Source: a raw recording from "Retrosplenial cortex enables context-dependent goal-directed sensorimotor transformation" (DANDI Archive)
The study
Thirsty head-fixed mice learn to lick for water within 1 s of a brief single-whisker deflection, but only in one of two background noises, which alternate every 20 trials; licking after a tone is always rewarded. The authors ask how context changes the flow of cortical activity from sensation to movement.

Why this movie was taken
It is one of many task recordings, not chosen for what it shows, and may be uneventful. Awake female mouse PB176, left dorsal cortex imaged through the cleared skull; marker jRGECO1a (mouse line inferred), brighter with more neuronal population calcium. One dF/F panel, black -3.2%, white +9.9%, relative to each pixel's 25th percentile in the clip. Anterior right, lateral up, midline at the bottom; top right corner is outside the brain. Approximate positions (x, y, % from top left): whisker S1 (36,42), whisker S2 (34,26), auditory (26,18), whisker M1/M2 (70,81), retrosplenial (43,90). Logged: whisker deflection in pink noise (unrewarded) 2.9 s; tone in brown noise (whisker-rewarded) 12.6 s; no-stimulus trial 22.4 s; no lick response in any. Other movements are unlisted. 200 frames, 0.15 s each (15 raw frames averaged), lightly smoothed; pixels 27.8 µm. Single cells are unresolved; blood volume and movement also alter brightness, with no haemodynamic, motion or bleaching correction applied here.

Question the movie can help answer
Where and when does cortical brightness change, and do changes coincide with the logged events?

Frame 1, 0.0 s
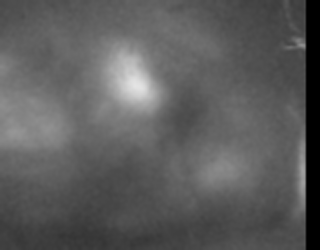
The dorsal cortex of an awake, thirsty mouse is already active in patches before any logged stimulus. Whisker input normally travels through brainstem and thalamus to S1 barrel cortex, which exchanges signals with S2 and whisker motor cortex; frontal motor areas can then help turn sensation into licking. Here jRGECO1a reports summed calcium in neuronal cell bodies and neuropil, lagging spiking somewhat. The experiment asks whether background noise, by setting whether a whisker deflection is worth a lick, changes that flow. This clip offers an unrewarded deflection, a tone and a no-stimulus trial, all without a lick response.

Now, lateral somatosensory cortex is strongly active: an elongated focus between the approximate S1 and S2 positions, and slightly anterior to both, reaches roughly +8%. A weaker patch lies in frontal cortex just lateral to the whisker M1/M2 position, and another spreads over posterior cortex, probably visual areas. Medial cortex, including retrosplenial, stays near baseline. Since the first deflection comes at 2.9 s, this pattern is ongoing activity, perhaps spontaneous whisking or facial movement engaging sensory and motor areas together, though no movement record confirms it. The compact focus favours local neuronal activity over global blood-volume change, but haemodynamics may still contribute.

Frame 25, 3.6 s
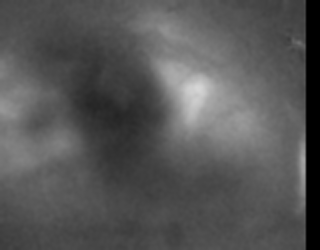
Cortical activity has shifted from whisker somatosensory cortex to a more anterior, lateral territory, at the tongue and jaw part of sensorimotor cortex. The whisker S1 focus waxed and waned spontaneously, reaching about +9% near 1.2 s, but it had fallen back to baseline just before the deflection. In the first frame after 2.9 s, S1 and S2 step up together to about +5 to 6%, as whisker input would predict. Medial cortex follows within a frame: limb cortex reaches about +5%, whisker M1/M2 and retrosplenial cortex +3 to 4%, and most of this subsides by 3.3 s. Place and timing fit an evoked response, and deflections in two other mice of this dataset raise S1 at nearly the same site. Unprompted S1 steps are sometimes as large, however, so this single trial cannot prove it.

By 3.6 s, S1 is about 1% below baseline while tongue/jaw cortex reaches roughly +7%. Inhibition or withdrawal of excitatory drive may be quieting S1. In trained mice, orofacial cortex can be briefly suppressed after a rewarded whisker stimulus (PMC8285666); no such dip appears here. Facial or jaw movement may drive the rise, but with no lick response it cannot be read as a lick command. Posterior activity persists, more weakly.

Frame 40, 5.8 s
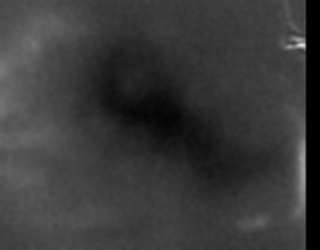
The anterior sensorimotor activity ends in one last strong burst, and a low-activity trough then replaces it from whisker S1 toward frontal cortex. S1 stays low at 3.9 s, then partly recovers by 4.3 s as activity rises broadly, including posterior cortex. The strongest focus alternates between tongue/jaw cortex and somatosensory cortex just behind it, in the latter at 5.4 s at roughly +4 to 5%. At 5.6 s both fire together, the posterior focus reaching about +9% and tongue/jaw cortex about +7%. This alternation may reflect changing facial or body movement rather than one travelling wave.

The burst is gone one frame later, and by 5.8 s the trough reaches about −3%, ending just lateral to whisker M1/M2. A swing from the clip's strongest levels to below baseline within 0.3 s is too quick for blood volume; shared loss of excitatory drive or active inhibition across connected sensorimotor areas is likelier. Nearly 3 s after the deflection, it is also too late to read as a direct whisker response. Posterior-lateral cortex stays mildly active, so the quieting is regional.

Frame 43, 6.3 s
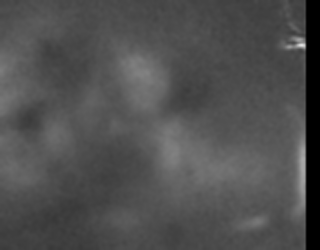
Sensorimotor cortex leaves its trough piece by piece. At 6.0 s the probable orofacial territory rises to about +3%, while whisker S1 and the cortex just anterior to it stay depressed. By 6.2 s that territory is back near baseline, and a compact focus anterior to S1 and S2 reaches roughly +4%, with a smaller one at the posterior edge of S1. By 6.3 s the main focus is weakening and a fainter patch appears medial and anterior to it, probably in limb sensorimotor cortex, extending weakly toward frontal cortex.

Separate body-part representations may become active in turn as the mouse moves, though movement is unrecorded; alternatively, these are the brief synchronized fluctuations of a resting cortex. The orofacial signal falls within one 0.15 s frame, faster than the roughly 0.4 s half-decay of jRGECO1a reported for cortical cells after sustained drive (PMC4846379). Vessel edges do not shift at the same moment, so gross tissue motion is not an obvious explanation. No logged event falls here, and whisker M1/M2 shows no distinct rise.

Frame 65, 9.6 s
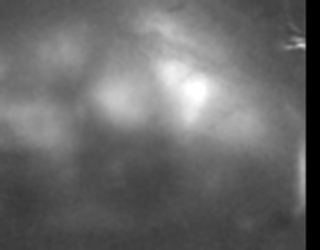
Whisker S1 and the probable orofacial territory, which earlier mostly took turns, now become active together. At 6.9 s a compact focus at S1's anterior edge reaches roughly +8% while orofacial cortex is low; a weak frontal patch lateral to whisker M1/M2 is also active, perhaps a motor partner. By 7.4 s the focus has collapsed, and posterior-medial cortex, including part of retrosplenial, dips to about −3% for a single frame, too briefly for a blood-volume change. At 7.8 s the S1-edge focus flares again to about +8%, and the frontal patch returns with it, strengthening the idea of a coupled pair.

Orofacial cortex then joins. Orofacial and S1 foci coincide at 8.6 s, weaken at 9.0 s and strengthen by 9.6 s, when orofacial cortex reaches at least +9.9% and S1 about +7%. This co-activation argues against fixed mutual suppression; a combined face and whisker movement is a plausible but unrecorded cause. Posterior cortex and a patch at the auditory position also brighten about 3 s before the tone, so auditory-side activity here is not tone-evoked.

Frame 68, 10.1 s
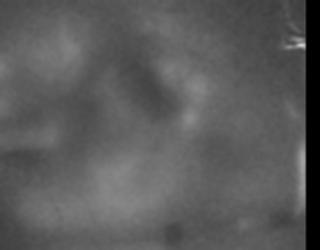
Lateral sensorimotor co-activation peaks and then breaks up, with whisker S1 switching off before the probable orofacial territory. S1 climbs to about +9% at 9.8 s and falls to about +4% by 9.9 s, while orofacial cortex stays near the top of the scale until 9.9 s and drops to about +3% by 10.1 s. The two areas can therefore share a burst yet end it separately, perhaps because different body parts stop moving at different times.

Posterior-medial cortex plunges below −3.2% at 9.8 s and recovers by the next frame. Blood volume rarely changes that quickly, and vessel edges stay unchanged, so a brief synchronized silence there, perhaps driven by inhibition, is plausible, although the fall outpaces what is known of the indicator's clearance.

By 10.1 s, a broad patch medial to S1, probably limb and trunk cortex reaching toward retrosplenial cortex, rises to about +3%. Whisker M1/M2 forms no clear focus, and the tone is still 2.5 s away, so this reorganization is not stimulus-evoked.

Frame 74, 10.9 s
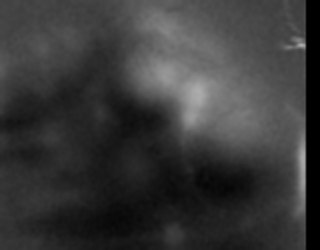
Probable orofacial cortex starts a second burst while most of the cortex behind and medial to it goes quiet. From about +3%, a chain of foci there climbs to roughly +8 to 9% by 10.5 s. A weaker anterior patch, perhaps jaw or tongue motor cortex, rises with it, which fits a sensorimotor network engaged by facial movement. The burst roughly halves by 10.7 s, then partly recovers to about +5%. Whisker S1 does not join, apart from a brief, weak spot at its posterior edge, so the two areas uncouple again.

The quieting is uneven: posterior and retrosplenial cortex dip at 10.2 s, the medial limb/trunk patch fades, and posterior-lateral cortex rebounds to about +2% at 10.8 s. One frame later a trough near −3% runs from posterior cortex through S1 to just lateral of whisker M1/M2. Withdrawal of shared excitatory drive is plausible. Lateral cortex stays bright, so uniform dimming is unlikely, and the fast onset argues against blood absorption. The tone is still 1.7 s away.

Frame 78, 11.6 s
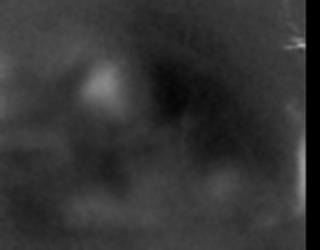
Activity drifts backward from probable orofacial cortex into whisker somatosensory cortex, so S1, which stayed out of the start of this burst, joins late and outlasts it. At 11.1 s the strongest focus, about +7 to 8%, lies in somatosensory cortex anterior to S1, with a weaker orofacial partner near +5 to 6%. Activity extends into S1 at 11.3 s, one focus sits at S1's anterior edge by 11.4 s, and by 11.6 s a compact one lies between S1 and S2 at about +4 to 5%, while orofacial cortex falls to about −2 to −3%. Last time S1 switched off first, so the order is not fixed. The stepwise backward shift suits spread through local connections, though facial and whisker movements recruiting neighbouring maps in turn would look similar.

Posterior-medial cortex again drops below −3.2% for a single frame at 11.3 s, as at 9.8 s, perhaps a recurrent brief silence of this region. Cortex just lateral to whisker M1/M2 recovers to slightly above baseline, without a strong focus. The tone is still 1 s away.

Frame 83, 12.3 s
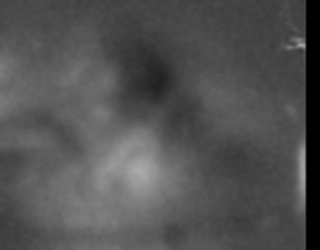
Activity moves out of whisker cortex, first to posterior cortex and then to a medial site, while a deep trough sweeps backward across the lateral map. Posterior cortex, probably visual, flares to about +6 to 7% at 11.7 s as the S1–S2 focus fades, halves by 11.8 s and is largely below baseline by 12.0 s.

The trough deepens below −3.2% from orofacial toward frontal cortex at 11.8 s. By 12.0 s frontal cortex is recovering while S1 and cortex behind it darken. Excitatory drive may be withdrawn from these areas in turn, or a wave of inhibition may follow the backward passage of the preceding burst.

Medial to S1, probably in limb cortex, a focus persists from 11.8 s and grows to about +5% by 12.3 s, surrounded by broader activity. Its build-up over several frames contrasts with the one-frame flares nearby and suits local neuronal drive, perhaps from limb or postural movement. Whisker M1/M2 forms no focus. The tone is still 0.3 s away, so this rise must not be counted as tone-evoked.

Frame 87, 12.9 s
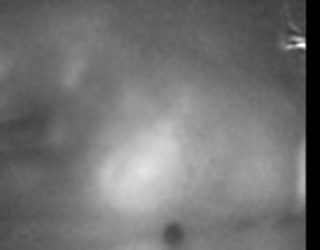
The tone arrives as cortex is quieting, and within about 0.3 s a broad sensorimotor surge follows. The limb patch spreads and weakens at 12.4 s and is nearly gone by 12.6 s.

Near the auditory position, a small focus appears at 12.6 s and strengthens to about +3% by 12.8 s, as tone-driven thalamic input would predict. It is modest, however, and lies where a stronger patch appeared at 9.6 s without a tone. S1's anterior edge and a neighbouring anterior site also brighten at 12.8 s, while posterior-medial cortex, behind the retrosplenial landmark, drops below −3.2%.

By 12.9 s, limb cortex leaps to about +8%, with frontal, tongue/jaw and whisker M1/M2 cortex rising to about +3 to 5%. The limb and retrosplenial jumps are their largest in the clip. The pattern closely resembles this mouse's response to a rewarded tone with licking in another recording, so the tone probably triggered a stereotyped movement or arousal response even though no lick was logged. Sounds can evoke whisking and body twitches in mice within about 0.1 s (PMC13326863). Flicker of the tissue outside the brain also fits movement, but one trial cannot prove an evoked response.

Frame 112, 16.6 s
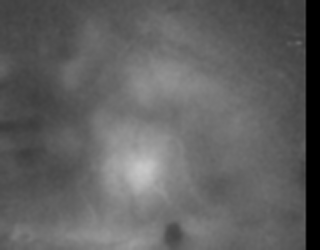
Limb cortex, medial to whisker S1, now holds a burst for more than 3 s after the tone, far longer than a simple sensory response would need. The patch dips to about +5 to 7% at 13.5 s, reaches at least +9.9% by 14.4 s, and contracts to a small core near +7% only at 16.6 s. Meanwhile the rest of the cortex stops flickering: frame-to-frame changes in S1 and tongue/jaw cortex shrink about fourfold from their level before the tone. Barrel cortex neurons lose slow membrane-potential fluctuations when a mouse whisks (PMC10263341), so arousal or movement has probably moved cortex into an active state, with returning body-sense input sustaining limb cortex.

Tongue/jaw cortex stays at about +5 to 7% until 14.7 s, alongside a frontal arc that includes whisker M1/M2, and both then fade. The map strongly resembles this mouse's rewarded tone with licking, so mouth movement is possible, though no lick response was logged. A streak beside auditory cortex persists and lies slightly anterior and medial to the patch seen at the tone.

Retrosplenial and midline brightening, peaking at 14.7 s, includes branching vessel lines. A calcium-insensitive control shows similar lines during licking, so blood or motion contributes there; its limb site rises only about 1.5%, so the limb signal is mainly neuronal.

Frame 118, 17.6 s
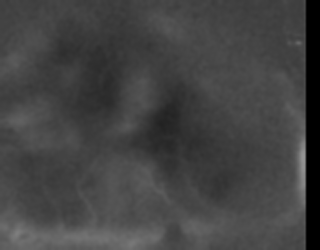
The long limb burst finally ends as activity returns to lateral sensorimotor cortex, which then fires again briefly before quieting. Limb cortex falls steadily from about +7% to +3 or 4% by 17.1 s and is near +1% by 17.6 s, a pace that fits jRGECO1a clearing after drive stops. Meanwhile whisker S1's anterior edge and probable orofacial cortex brighten together, peaking near +6% at 17.0 s with a weaker frontal arc, as if facial or whisker movement were replacing limb or postural movement.

That network collapses by 17.2 s, then a single compact focus anterior to S1 and S2 reaches about +6% at 17.4 s and nearly vanishes one frame later. Such flashes were absent during the limb burst, so cortex has probably slipped back from an active state into its earlier fluctuating one, with synchronized local bursts. The fall outpaces published indicator clearance, but the vessel lines fade gradually rather than jumping with it. By 17.6 s a mild trough flanks the site and runs toward M1/M2. No logged event falls here.

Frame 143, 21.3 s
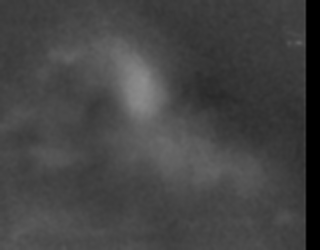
Sensorimotor cortex passes from deep quiet to a burst in probable orofacial cortex, then hands activity back to whisker-related cortex. The earlier mild trough deepens to about −3.2% between S1 and orofacial cortex at 18.1 s, persists at 18.8 s and has largely lifted by 19.1 s. Reduced shared excitation could produce this pause; because it lasts nearly a second and follows the 17.0–17.4 s bursts by about as long, a delayed blood-volume rise may deepen it.

Orofacial cortex then builds unevenly to about +6 to 7% between 20.2 and 20.7 s. S1 instead dips at 20.1 s to roughly −2%, and the low zone lies more medially, probably in limb cortex, by 20.7 s. At 20.9 s orofacial and S1 foci are active side by side; by 21.0 s a single focus anterior to S1 reaches about +5% and orofacial cortex has nearly stopped. By 21.3 s a focus at S1's anterior edge remains near +4%, with a weak band toward frontal cortex. This repeats the order seen at 10.5–11.6 s, perhaps facial movement followed by whisking. The no-stimulus trial is still 1.1 s away, so the sequence is ongoing activity.

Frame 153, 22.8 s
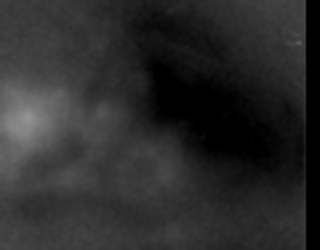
Whisker-related cortex flares twice without any stimulus, then sensorimotor cortex goes quiet while posterior cortex stays active. The focus at S1's anterior edge climbs to about +8% at 21.6 s, with a neighbouring anterior site and a frontal patch lateral to whisker M1/M2 near +4 to 5%, suggesting a sensory-motor network recruited together, perhaps by whisking. It subsides by 21.8 s, and S1 dips below baseline by 21.9 s. The same pattern returns weaker at 22.4 s, near +5%, and is gone one frame later. This burst coincides with the no-stimulus trial, showing that somatosensory activity at a trial time need not be evoked. It lies anterior to the S1 and S2 sites that rose after the 2.9 s deflection, however, so it does not imitate that response closely.

By 22.8 s a trough below −3.2% spans orofacial to frontal cortex, probably from lost excitatory drive or inhibition, perhaps deepened by delayed blood absorption. Posterior cortex, probably visual, builds more steadily from 21.8 s to about +4 to 5%, which better suits sustained neuronal drive.

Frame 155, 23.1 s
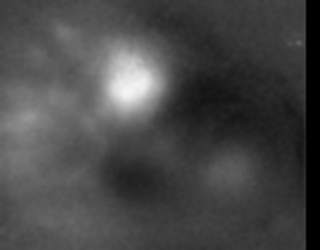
Whisker somatosensory cortex bursts again, now without any logged stimulus to drive it. By 22.9 s, a focus just anterior to S1 and S2 jumps from slightly below baseline to about +8%, with an arm reaching back into S1. By 23.1 s it is rounder and stronger, near +9%, and the arm has faded. jRGECO1a rises quickly enough to report such synchronized firing, and persistence into a second frame favours neuronal activity over a momentary optical disturbance.

A frontal patch just lateral to whisker M1/M2 rises with it, but only to about +1 to 2%, as if a motor partner were weakly recruited. This is the third flare since 21.6 s, roughly 0.7 s apart, perhaps from repeated whisking bouts, though whiskers are unrecorded.

The anterior trough partly lifts, while probable limb cortex dips to about −1.5%, perhaps through inhibition or lost drive. Posterior cortex stays active but becomes less focal.

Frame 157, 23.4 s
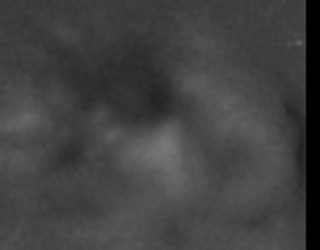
Activity leaves whisker somatosensory cortex abruptly and appears briefly in probable limb sensorimotor cortex, medial and anterior to S1. By 23.3 s the focus anterior to S1 and S2 has dropped from about +9% to +2%, while limb cortex, bordering and partly overlapping the recent dip, reaches about +5%. By 23.4 s limb activity has roughly halved and the former whisker focus lies near −1%.

Body-part maps may again be engaged in sequence, perhaps as whisking gives way to a limb or postural adjustment; local spread is possible, but no continuous moving front is visible. The whisker collapse is faster than jRGECO1a usually clears, yet vessel edges stay still, so its speed remains unexplained rather than a sign of tissue motion.

The frontal patch beside whisker M1/M2 fades as well, whereas a band from orofacial to frontal cortex recovers from its trough to about +1%, suggesting returning excitatory drive. Posterior cortex weakens. No logged event falls here.

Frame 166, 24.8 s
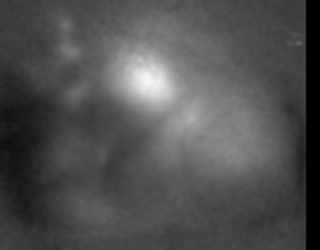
Activity crosses lateral sensorimotor cortex in short bursts, interrupted by a deep medial trough, before whisker-related cortex fires strongly again. The limb focus fades as one anterior to S1 reaches about +6% at 23.7 s. It lies more anteriorly, probably in orofacial cortex, at 23.9 s, then weakens as a second focus appears near S1 at 24.0 s. Successive facial and whisker movements could recruit these neighbouring maps, though movement is unrecorded.

At 24.3 s, cortex from posterior areas to the region medial to S1 is below −3.2%. One frame later the trough has lifted and a burst of about +7% fills whisker S1 and the cortex toward S2, with a weak frontal partner: the silence may release a rebound, or both may belong to one synchronized fluctuation.

By 24.6 s only a small focus of about +4 to 5% remains at S1's posterior edge. At 24.8 s, cortex anterior to S1 and S2 jumps to nearly +9.5%, with frontal cortex well lateral to whisker M1/M2 near +4%. That joint rise suggests recruitment of a sensory-motor network; whisker M1/M2 itself forms no focus and no logged event falls here.

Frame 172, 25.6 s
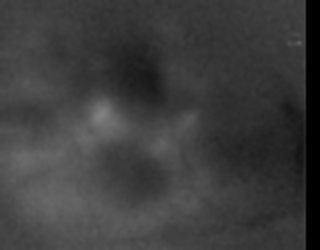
Activity advances from whisker-related cortex into probable orofacial cortex, recruits frontal cortex, then collapses. The focus anterior to S1 and S2 stretches forward at 24.9 s, has two lobes by 25.1 s, and gives way to an orofacial focus that peaks near +9% at 25.4 s. Overlap between steps makes local cortical spread more plausible than in earlier abrupt handoffs, though successive whisker and face movements could also produce it. A separate focus between S1 and S2 appears at 25.2 s and fades, so this is not one simple wave.

Frontal cortex reaches about +4 to 5%, and a faint patch just lateral to whisker M1/M2 joins at 25.2 s, perhaps as motor areas are engaged. Behind the burst, S1 and neighbouring cortex darken by 25.5 s, consistent with lost excitation or inhibition.

By 25.6 s orofacial and frontal cortex are at or below baseline, leaving a small focus at S1's posterior edge near +3 to 4%. The final one-frame drop outpaces published jRGECO1a clearance without any shift of vessel edges, suggesting a synchronized shutdown rather than tissue motion. No logged event falls here.

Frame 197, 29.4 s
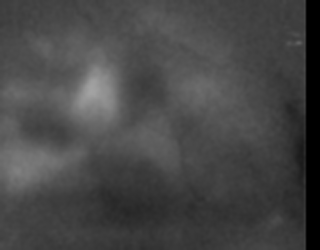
Sensorimotor cortex alternates between deep pauses and short orofacial bursts, then activity returns to whisker somatosensory cortex. At 26.3 s, probable limb cortex and a frontal patch bordering whisker M1/M2 rise together to about +3%, perhaps during limb or postural movement, and orofacial cortex follows at about +5% by 26.6 s. At 26.9 s a trough near or below −3.2% crosses posterior, central and frontal cortex, but one frame later orofacial cortex fires at about +6% in its midst. By 27.6 s the deepest part lies over orofacial-to-frontal cortex, while a spot in S1 has recovered to about +2%. Excitatory drive therefore seems to leave and return to these areas at different times.

Orofacial cortex bursts again to about +5% at 28.1 s and is fading by 28.2 s; the thin line trailing back from it may mark a vessel. A cluster spanning the S1–S2 border reaches about +5% at 28.7–28.8 s, with a weak frontal partner, and is gone by 29.0 s. A new focus between S1 and S2 then forms by 29.4 s, with posterior cortex rising beside it. With no logged event nearby, this again looks like ongoing, perhaps movement-related, activity.

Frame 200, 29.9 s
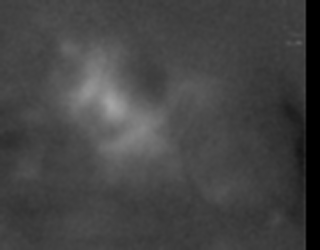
Whisker somatosensory cortex stays engaged as the clip ends, while its partners change from orofacial to limb cortex. At 29.6 s most of the cortex brightens together: a focus at whisker S1 reaches about +6%, tongue/jaw somatosensory cortex about +5%, and posterior cortex remains active. This could be a brief sensorimotor recruitment, perhaps with whisking and facial movement, riding on a wider arousal change. One frame later tongue/jaw cortex is back near or just below baseline, a faster fall than jRGECO1a clearance alone would predict; its cause is not clear.

As orofacial cortex drops, a band medial and anterior to S1, probably limb cortex, rises to about +4%. It persists at 29.9 s while S1 regains about +5%, with a weaker arm toward S2; neighbouring maps may be active together during movement. Whisker M1/M2 shows only a faint patch.

No logged event falls here. Spontaneous bursts this strong recur through most of the clip, pausing only during the long response after the tone, so a single trial is poor evidence for a brief whisker or tone response.

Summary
The dorsal cortex holds neighbouring body maps linked to frontal motor areas; jRGECO1a reports their pooled neuronal calcium, mixed here with blood and motion effects. For most of this clip, awake cortex flickered in focal bursts of one or a few 0.15 s frames. Whisker-related somatosensory cortex, often anterior to S1, flared at 0.0–0.5, 1.2, 2.1, 5.6, 6.9, 7.8, 9.8, 21.6, 23.1, 24.5 and 24.8 s. Tongue/jaw cortex burst at 3.6, 5.6, 9.6, 10.5, 20.4–20.7, 25.4, 27.0 and 28.1 s, sometimes with whisker cortex and sometimes in turn. Troughs crossed sensorimotor cortex between bursts (5.8, 10.9, 11.8, 18.1, 22.8, 26.9 s), usually too briefly for blood volume alone. After the tone the regime changed: limb cortex surged at 12.9 s and stayed strongly active until about 16.6 s, frontal and tongue/jaw cortex joined for about 2 s, and the flicker fell about fourfold, returning by 17 s. Many collapses outpaced published indicator clearance, but vessel edges did not shift with them and a calcium-insensitive control lacked such large interior steps, so their speed is unexplained rather than clearly motion.

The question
Largely yes for where and when; only partly for cause. After the 2.9 s deflection, S1 and S2 stepped from baseline to about +5 to 6% in one frame, at nearly the site seen in two other mice, and limb and whisker motor cortex followed. Unprompted S1 steps can be as large, and this mouse's other recorded deflection gave little, so it is a probable response, not a proven one. The 12.6 s tone is the strongest coincidence: a small auditory focus, then the clip's largest limb and retrosplenial jumps within about 0.3 s, in a pattern closely resembling this mouse's rewarded, licked tone elsewhere. The no-stimulus trial coincided with only a modest burst within an ongoing series. With one trial per type and no logged licks, context effects and lick commands cannot be tested.

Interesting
1. The tone was followed by about 3.5 s of sustained limb activity with little flicker elsewhere. Barrel cortex loses slow membrane-potential fluctuations during whisking (PMC10263341), so flicker may mark quiet wakefulness and its loss arousal or movement. The change: fairly sure; the cause: unsure. Compare flicker with face video and pupil size across sessions, including untriggered movements.

2. Many whisker-related flares peak about 1 mm anterior to the site that rose after the deflection, and share a frontal partner lateral to marked whisker M1/M2. They may belong to other facial whiskers or the nose rather than the stimulated whisker. Recurrence: fairly sure; identity: unsure. Map the face with local touch in the same mice.

3. Bursts moved backward from orofacial to whisker cortex at 10.5–11.6 s and forward at 24.8–25.4 s, but across the clip neither area consistently led. Limb cortex was likewise not reliably suppressed during whisker flares. Spread may be reversible, or movement order may vary. Low confidence. Use faster, haemodynamically corrected imaging with face video, and ask whether sequences survive without movement.

